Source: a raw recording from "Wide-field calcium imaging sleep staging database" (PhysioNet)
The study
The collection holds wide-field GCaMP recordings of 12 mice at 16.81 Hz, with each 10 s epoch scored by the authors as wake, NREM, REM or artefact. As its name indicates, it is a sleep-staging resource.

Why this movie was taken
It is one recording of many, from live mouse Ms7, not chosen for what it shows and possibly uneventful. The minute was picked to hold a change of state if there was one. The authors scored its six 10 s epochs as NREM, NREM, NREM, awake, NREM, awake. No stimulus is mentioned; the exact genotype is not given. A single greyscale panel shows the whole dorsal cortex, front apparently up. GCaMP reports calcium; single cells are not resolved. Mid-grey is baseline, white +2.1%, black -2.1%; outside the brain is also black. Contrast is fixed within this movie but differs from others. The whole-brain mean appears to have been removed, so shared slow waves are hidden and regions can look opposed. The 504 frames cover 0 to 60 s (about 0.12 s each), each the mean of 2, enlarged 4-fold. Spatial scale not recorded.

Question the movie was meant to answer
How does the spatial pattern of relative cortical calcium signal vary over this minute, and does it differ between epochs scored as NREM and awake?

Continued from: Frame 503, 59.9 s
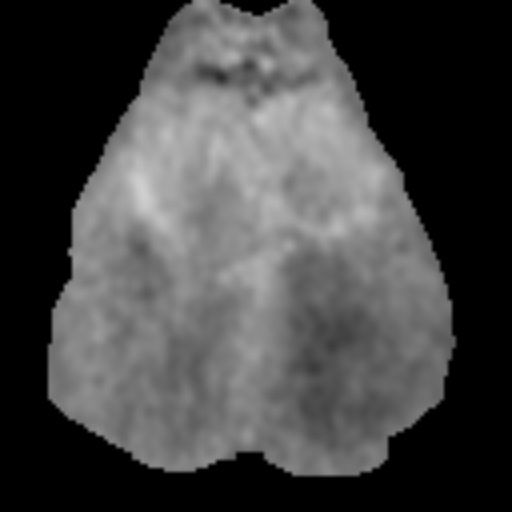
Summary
The dorsal cortex behaves as a few networks, often paired across the hemispheres, that take turns rising above a shared rhythm hidden by mean removal. In the first NREM epoch visual areas led near 1.9, 4.4 and 5.7 s, then medial motor cortex at 7.2 and 8.5 s. In the second, the lead passed from motor (13.6 s) through limb and parietal to visual areas (14.6 s), and paired limb sensorimotor areas peaked at 19.2 s before the lead moved forward and collapsed by 20.0 s. In the third, anterior and posterior leads alternated: posterior at 21.1 s, anterior at 22.3 s, parietal then visual at 24 s, visual at 25.5 s, and visual then parietal at 28 s. Successive slow waves probably recruit different networks through callosal and thalamic connections.

In the awake epoch from 30 s, visual areas stayed low while sensorimotor and parietal cortex surged at 35.0, 38.6 and 39.6 s. Anterior and visual leads alternated again in NREM from 43.9 to 49.9 s. After 50 s, scored awake, visual areas led once more at 50.5 s; frontal motor cortex then stayed raised from 53.3 to 57.9 s, parietal and limb cortex surged at 58.1 s, and frontal cortex led at 59.6 s.

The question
The movie answers the first half clearly: the relative pattern varies greatly, between anterior (22.3, 43.9 s), visual (24.1, 49.9 s) and sensorimotor (19.2, 38.6 s) leads, often within half a second. It answers the second half only partly. Visual cortex averaged 0.3 to 0.4% below the brain mean in the two awake epochs, against -0.15 to +0.05% in the four NREM epochs. It was the highest region in 5 to 36% of NREM frames but in none of one awake epoch and 1% of the other. Regional swings faster than 0.5 Hz were about a third larger in NREM. Paired sensorimotor and anterior leads occurred under both labels. A second recording of this mouse shows fewer visual leads in awake epochs too, but not the larger fast swings. Elsewhere, motor cortex is more active in wakefulness than in sleep (PMC9653484). With few epochs and slow drift the difference remains tentative, and absolute activity and shared slow waves cannot be judged.

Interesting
1. The lead travelled in both directions: front to back at 13.6 to 14.6 s, parietal to visual at 23.9 to 24.1 s, but visual to parietal at 27.8 to 28.2 s and parietal to motor at 19.4 to 19.8 s. Up states may start and spread either way along connected pathways. Confidence in the order is moderate, in true propagation low; unsubtracted data and laminar electrodes would test this.

2. Visual leads were lopsided, and the favoured hemisphere switched: one side from 1.9 to 5.7 s, the other at 24.1, 27.9, 43.7 and 47.8 s. A switch argues against fixed uneven optics or GCaMP expression, so local slow waves may start on either side with incomplete callosal sharing. Confidence is moderate; bilateral electrodes, then silencing the callosum, would help.

3. The venous bar between bulbs and frontal cortex, the mid-cortical arc and a small lateral patch are fixed in place but change sign together, the arc opposite to the other two. The bar does not follow the rear of the sagittal sinus, so it is not simply an inverted copy of the hidden brain mean. Blood volume, whose slow swings in mice are larger in NREM than in quiet waking (PMC7758068), and small movements, as probably at 5.5 s, are likelier causes. Confidence is moderate that these features are not neuronal, low for proportions; reflectance imaging and motion tracking would separate them.

